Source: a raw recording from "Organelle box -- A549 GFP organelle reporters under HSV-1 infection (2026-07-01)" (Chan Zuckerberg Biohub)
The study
Live human lung adenocarcinoma cells (A549), each well carrying one GFP-tagged organelle marker, are filmed uninfected or infected with mCherry-tagged herpes simplex virus 1 (HSV-1) at MOI 3. For this marker there are 9 uninfected fields (A5) and 16 infected fields (B5).

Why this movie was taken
It is one of the uninfected control fields, for comparison with infected ones. It was not chosen for what it shows and may be uneventful. Four panels show one field: top left, GFP-tagged G3BP1 (a stress granule marker), a maximum projection that may not span the cells' whole depth; top right, label-free phase; bottom left, the virus's mCherry channel; bottom right, Hoechst (DNA). The last three are single planes. Spinning-disk confocal, 0.351 µm per pixel, 7 frames at 0, 3, 6, 9, 12, 15 and 18 h, timed from virus addition to the infected wells. Fluorescence has gamma 0.7 and fixed contrast; bright parts can saturate. Bleaching, drift and focus are uncorrected. Cells can move, divide or detach unseen between frames. Fields may overlap and are not independent replicates.

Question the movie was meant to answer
Without virus, how do the G3BP1 signal, the cells and their nuclei look over 18 h, and does anything change?

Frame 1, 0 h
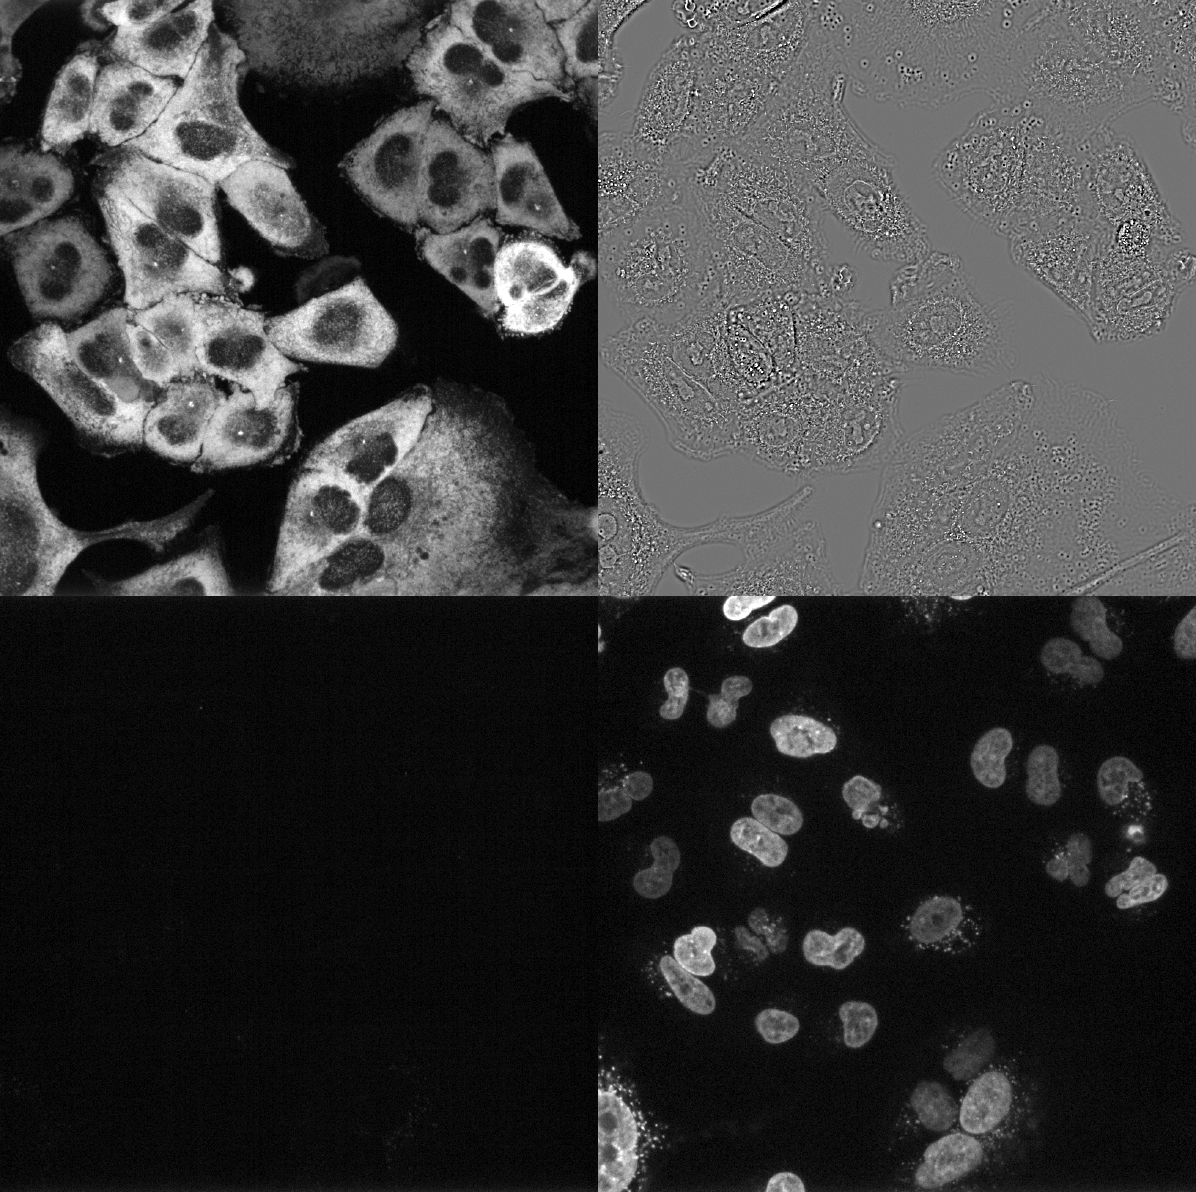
These A549 lung carcinoma cells carry GFP-tagged G3BP1, an RNA-binding protein that is normally dispersed through the cytoplasm. In other work, stress that phosphorylates eIF2α stalls translation initiation, and the mRNA released from ribosomes drives G3BP1 to condense into stress granules. Double-stranded RNA made during viral infection can trigger this through PKR, which HSV-1 counteracts. This uninfected field shows what the cells do without that challenge, and as expected the virus channel is essentially dark.

The cells look largely unstressed. G3BP1 fills the cytoplasm and is mostly kept out of the nuclei, without the many cytoplasmic foci of a stress granule response. Several cells do have a single bright dot beside or over the nucleus. One per cell suggests a centrosome-associated pool or a small condensate, but the marker alone cannot tell.

The population is uneven. Cells form cohesive islands with open space between them, beside very broad, thinly spread cells. One compact, very bright pair is probably thicker or recently divided. Many nuclei are lobed, one has small DNA bodies beside it, and a fine DNA thread seems to link two neighbours, suggesting faulty chromosome segregation before filming. Hoechst puncta around some nuclei could be dye in vesicles or cytoplasmic DNA.

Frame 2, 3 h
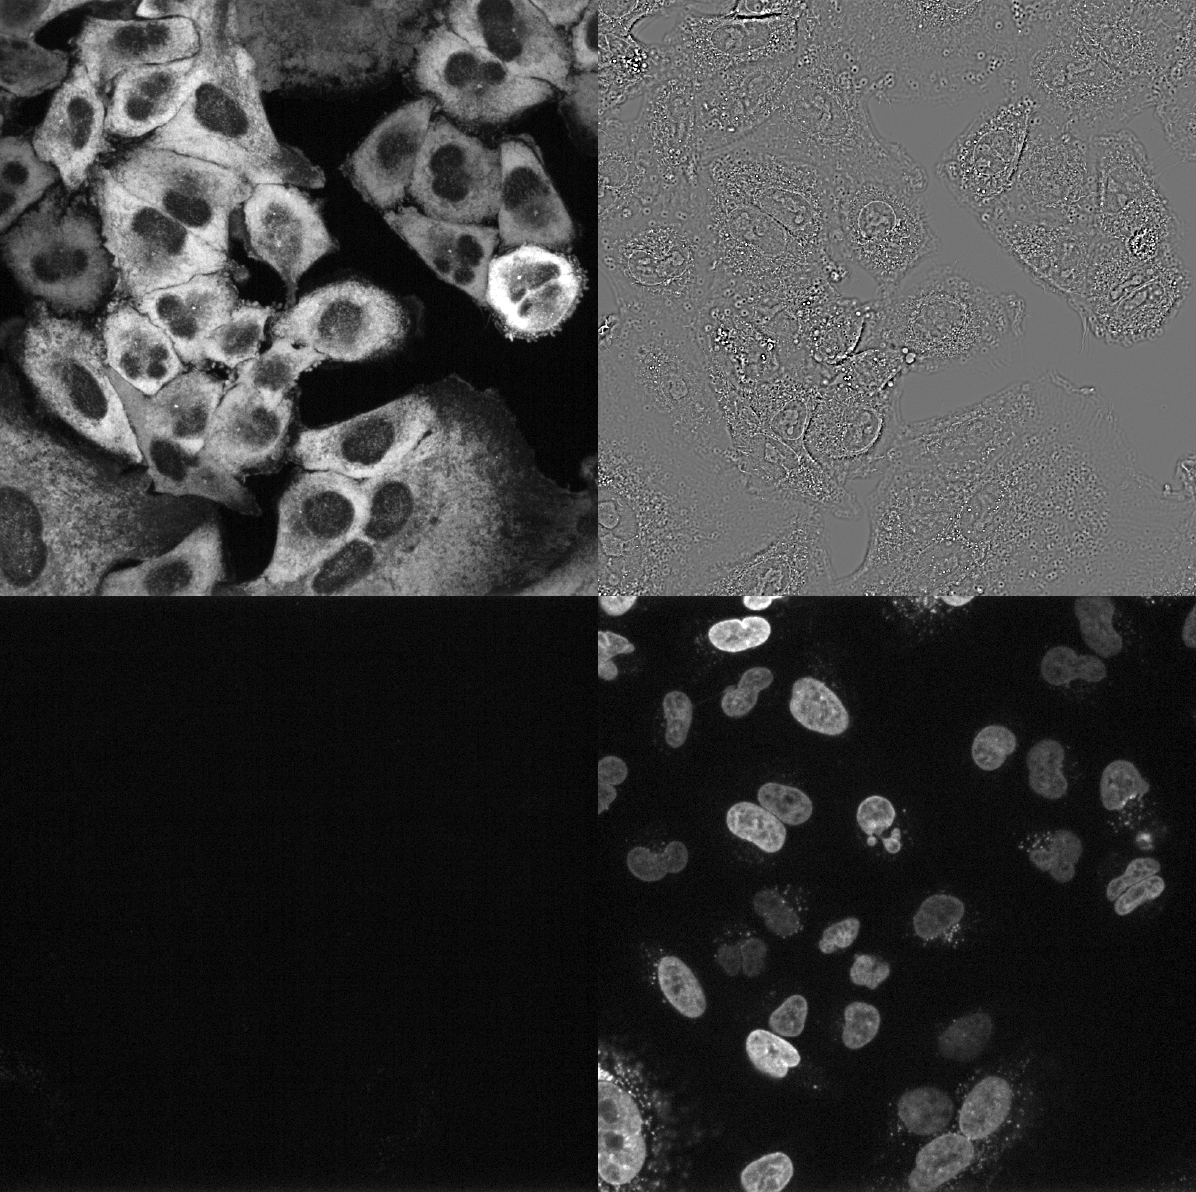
The uninfected cells are moving and rearranging without a stress granule response. G3BP1 stays dispersed through the cytoplasm, with isolated bright dots again in only some cells, and the virus channel remains dark.

The very large cell that reached out with a narrow arm at 0 h has spread a broad, thin sheet toward the central island, probably through actin-driven lamellipodial protrusion. The island has loosened and its cells have changed neighbours. Where it held one cell with a bilobed nucleus, two smaller cells with compact nuclei now lie side by side, each with a little over a third of the earlier Hoechst signal. Division during the unseen interval is likely, though migration could also have brought them together.

The bright pair has drawn into one rounded outline, but a thin band of G3BP1-rich cytoplasm still runs between its two closely pressed nuclei. Two tightly apposed cells or one binucleate cell would both fit. DNA bodies persist beside the nucleus noted earlier, supporting micronuclei. The DNA thread between the two neighbours also persists, fainter and longer as they move apart. It behaves like a chromatin bridge being stretched, and such a bridge would tie the two as sisters of a faulty division.

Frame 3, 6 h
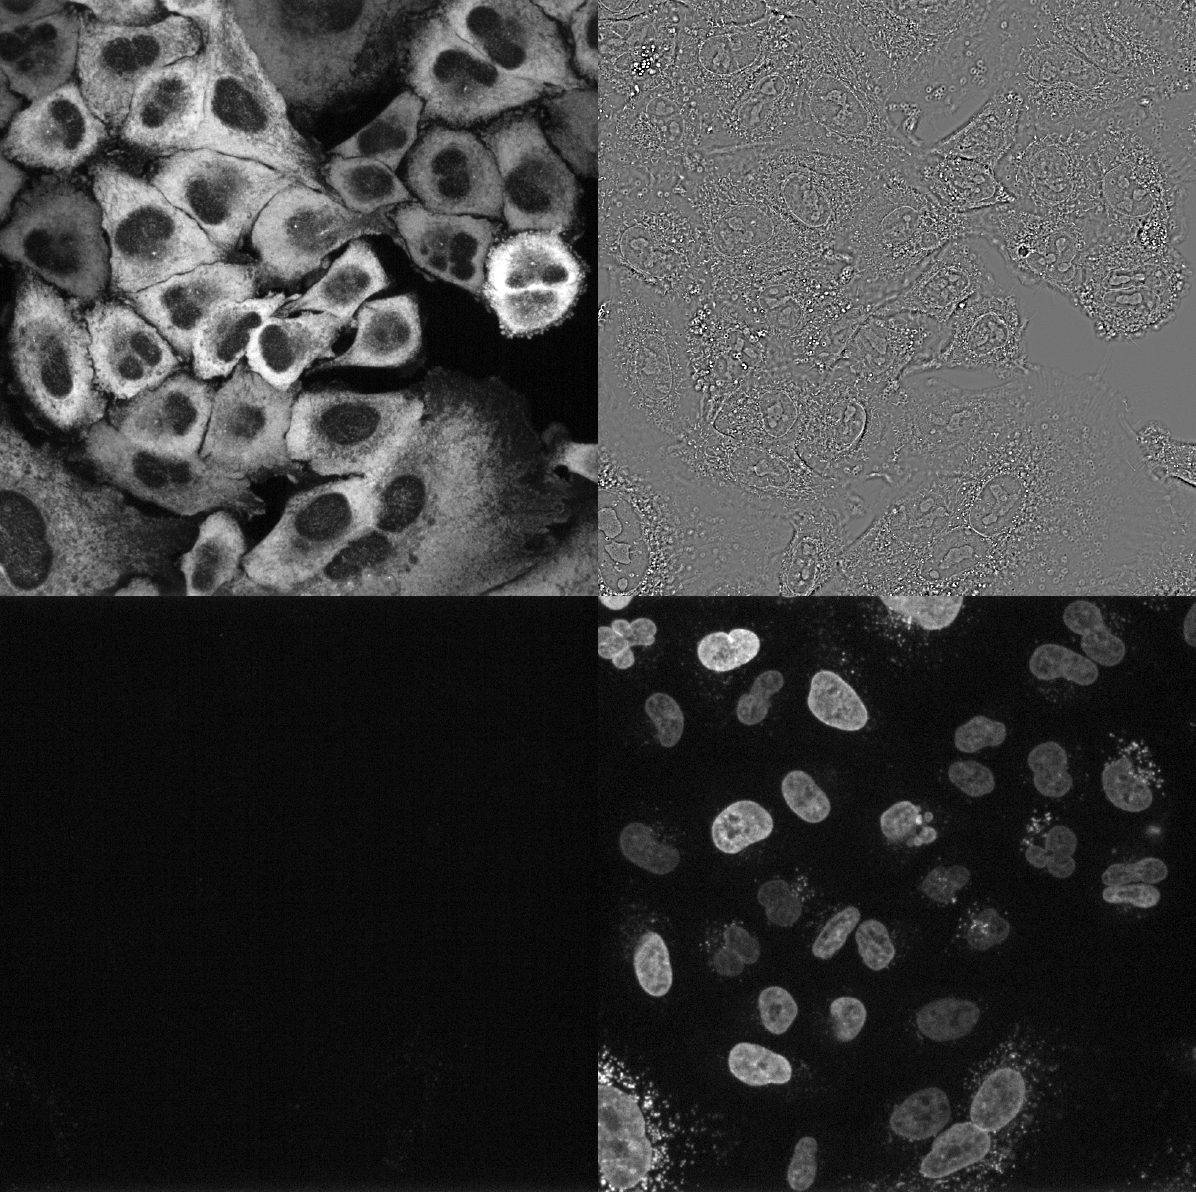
The uninfected cells are still proliferating and closing the space between them. In two places, one large nucleus at 3 h has become two smaller ones in adjacent cells: at the near edge of the right-hand island, and in the cell that led the central cluster into the gap. In each, the two new nuclei carry roughly half the parent's Hoechst signal apiece. Division between frames is the likeliest reading, although mitosis itself went unseen.

The micronucleated cell has migrated with its extra DNA bodies and extended a tapered process to the opposite island, helping bridge the gap. The DNA thread between the two neighbouring cells can no longer be found; it may have broken or left the focal plane as they separated. G3BP1 remains diffuse, with only sparse dots.

The bright pair keeps one rounded outline, with an unbroken band of G3BP1-rich cytoplasm between its nuclei, so it could still be two pressed cells or one binucleate cell. Hoechst puncta are more conspicuous around several nuclei, especially that of the giant cell at the lower left, favouring dye accumulating in vesicles, perhaps lysosomes. Faint specks in the virus channel around giant cells are probably autofluorescence.

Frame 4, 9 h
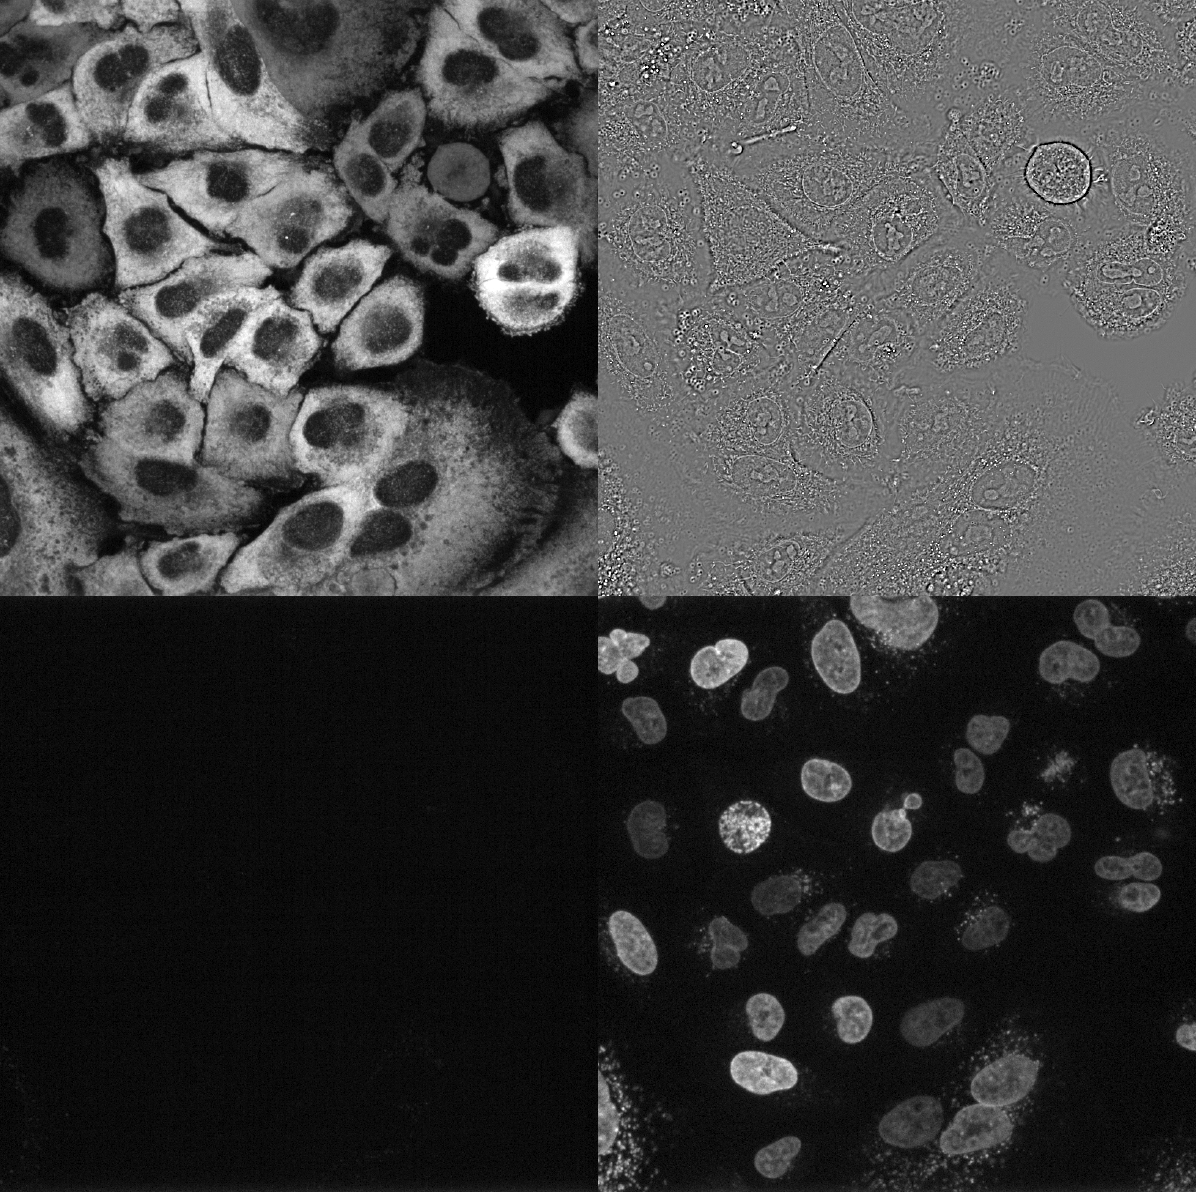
The uninfected cells are still cycling, and mitosis is now caught directly. In the right-hand island, the cell that had a bilobed nucleus at 6 h has rounded up. Its chromosomes form a ragged bar about 13 µm long across the cell's middle, and G3BP1 fills the cell with only a faint dip over them, so its nuclear envelope has probably broken down. Chromosome arms still stray from the bar, as in late prometaphase or early metaphase, though one Hoechst plane cannot fix the stage.

In the upper central island, a flat cell's formerly smooth nucleus has become coarsely speckled while still excluding G3BP1. This fits late prophase, with chromatin condensing inside an intact envelope. These cells strengthen the earlier inferred divisions.

The micronucleated cell has withdrawn its tapered process. Where several DNA bodies sat, there is now one round body, about 6 µm across, and a small bright bud on the nuclear rim beside it; focus or rearrangement could explain this. The cell has two bright G3BP1 dots, but there is still no widespread granule response. The bright pair still has a G3BP1-rich band between its nuclei, and neighbouring central cells have flattened and spread.

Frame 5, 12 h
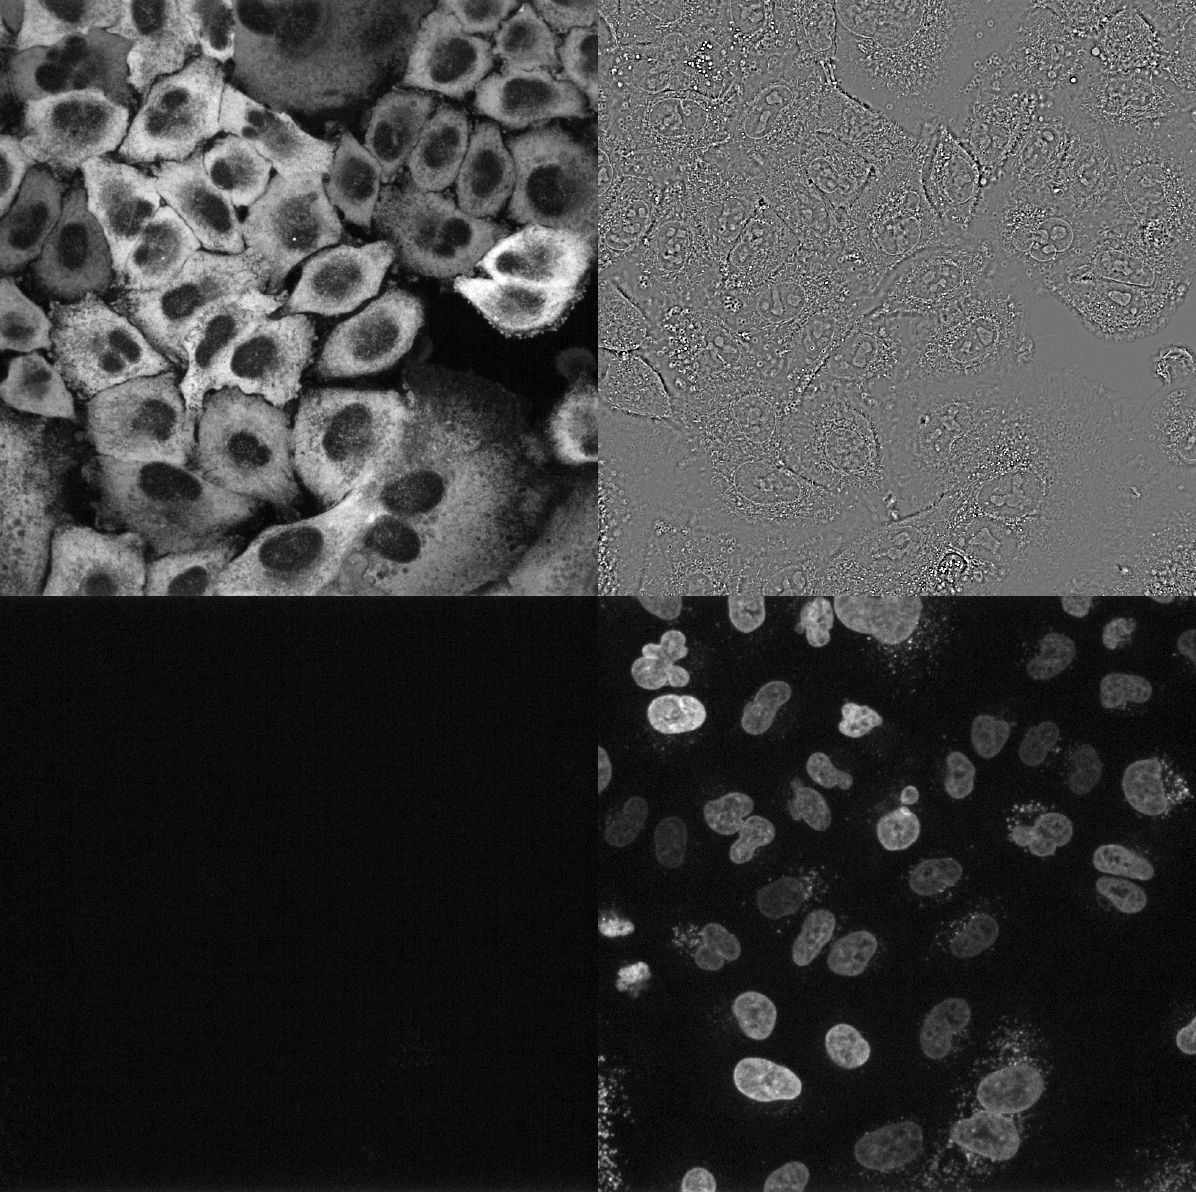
The uninfected cells have gone through a burst of division: visible nuclei rise from about 38 at 9 h to about 47. Both cells caught condensing or rounding at 9 h appear to have finished it. Where the rounded cell stood in the right-hand island, two flattened cells now have intact nuclei that exclude G3BP1, so envelopes have re-formed. The cell with speckled chromatin has likewise given way to two adjoining cells, supporting the prophase reading.

The weakly labelled cell at the left edge is now a pair sharing its dim G3BP1 and Hoechst signals. Below it, the elongated cell has been replaced by two small, separate cells with compact, irregular chromatin, probably just out of telophase. Others probably divided unseen too: the neighbour of the speckled cell, one of the two cells at the upper right, and the cell with a large nucleus beside the upper giant, where two bright, irregular nuclei suggest recent exit from mitosis.

The micronucleated cell keeps its DNA body but shows only one bright G3BP1 dot. No granule response accompanies this proliferation, and the virus channel remains dark. The bright pair now has a notch and a clear boundary between its nuclei, which favours two tightly pressed cells over one binucleate cell.

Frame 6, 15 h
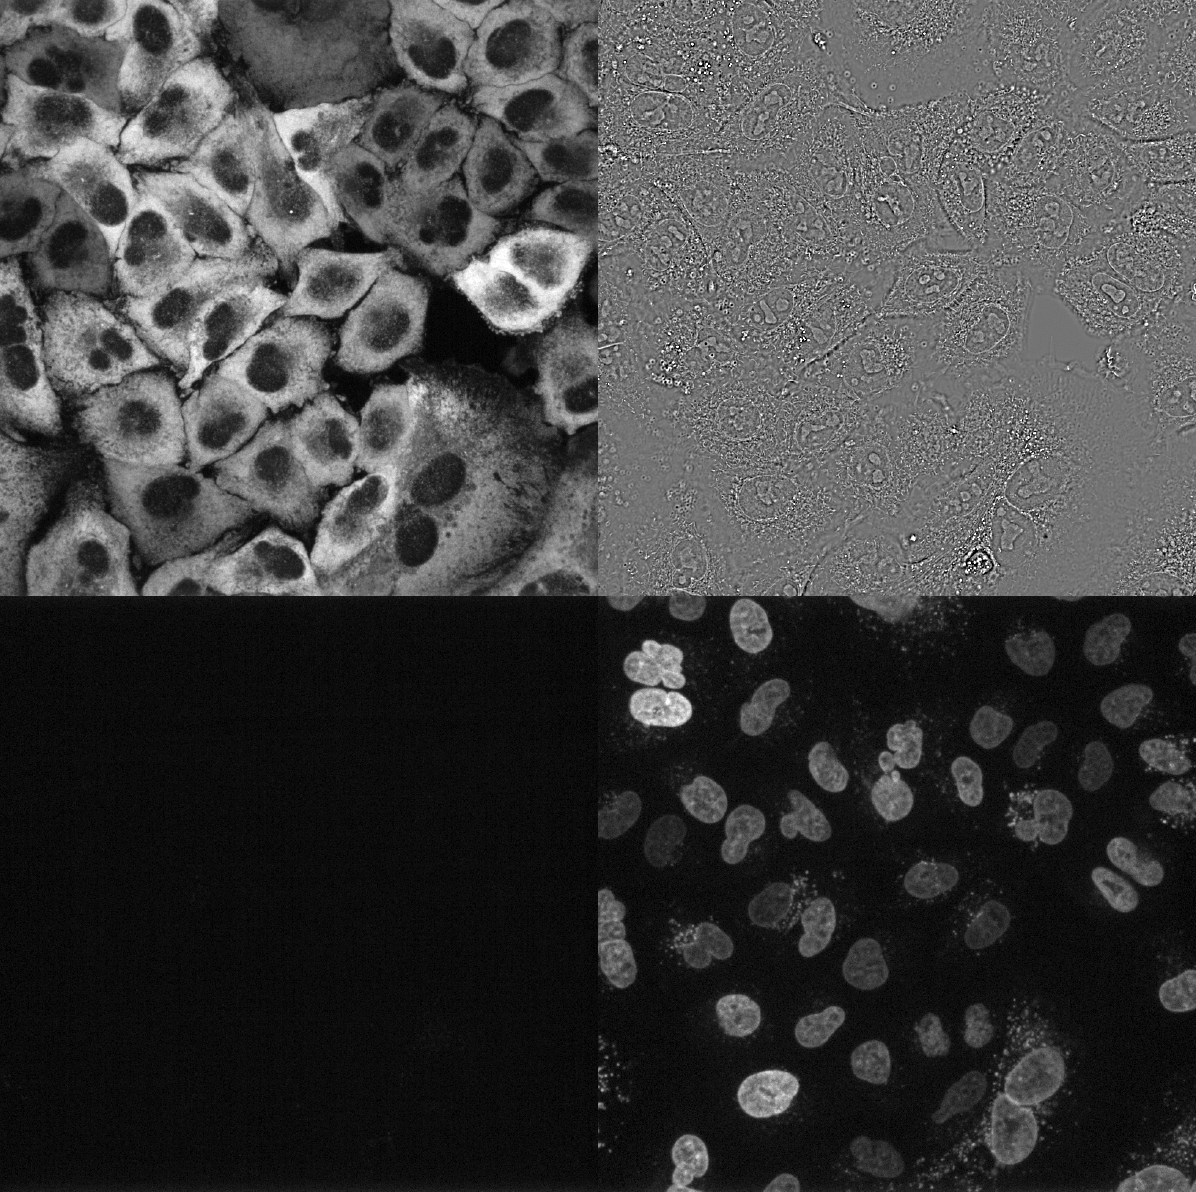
The uninfected cells keep dividing, and their daughters are packing into the space. At the upper-right edge, a large cell with Hoechst puncta has given way to two, each with a smaller nucleus and puncta beside it. Puncta divided between daughters fit dye-filled cytoplasmic vesicles, as suggested earlier. Around the giant binucleate cell, three more parents appear to have become pairs with smaller nuclei, though no mitosis was caught this time.

The newly divided pair at the left edge has larger, less condensed nuclei, consistent with entry into G1. A clear cleft separated these cells at 12 h, but their nuclei now abut with no sure boundary. The daughters may simply be pressed together or overlapping; a furrow that regressed would also fit, and the edge of the field hides the rest.

The giant cell keeps a broad front facing the shrinking gap. Fine radial streaks there lack G3BP1, perhaps where actin bundles exclude cytoplasm. The micronucleated cell keeps one bright G3BP1 dot; no granule response accompanies this crowding. The bright pair keeps its notch and a bright band between its nuclei, still fitting two tightly pressed cells.

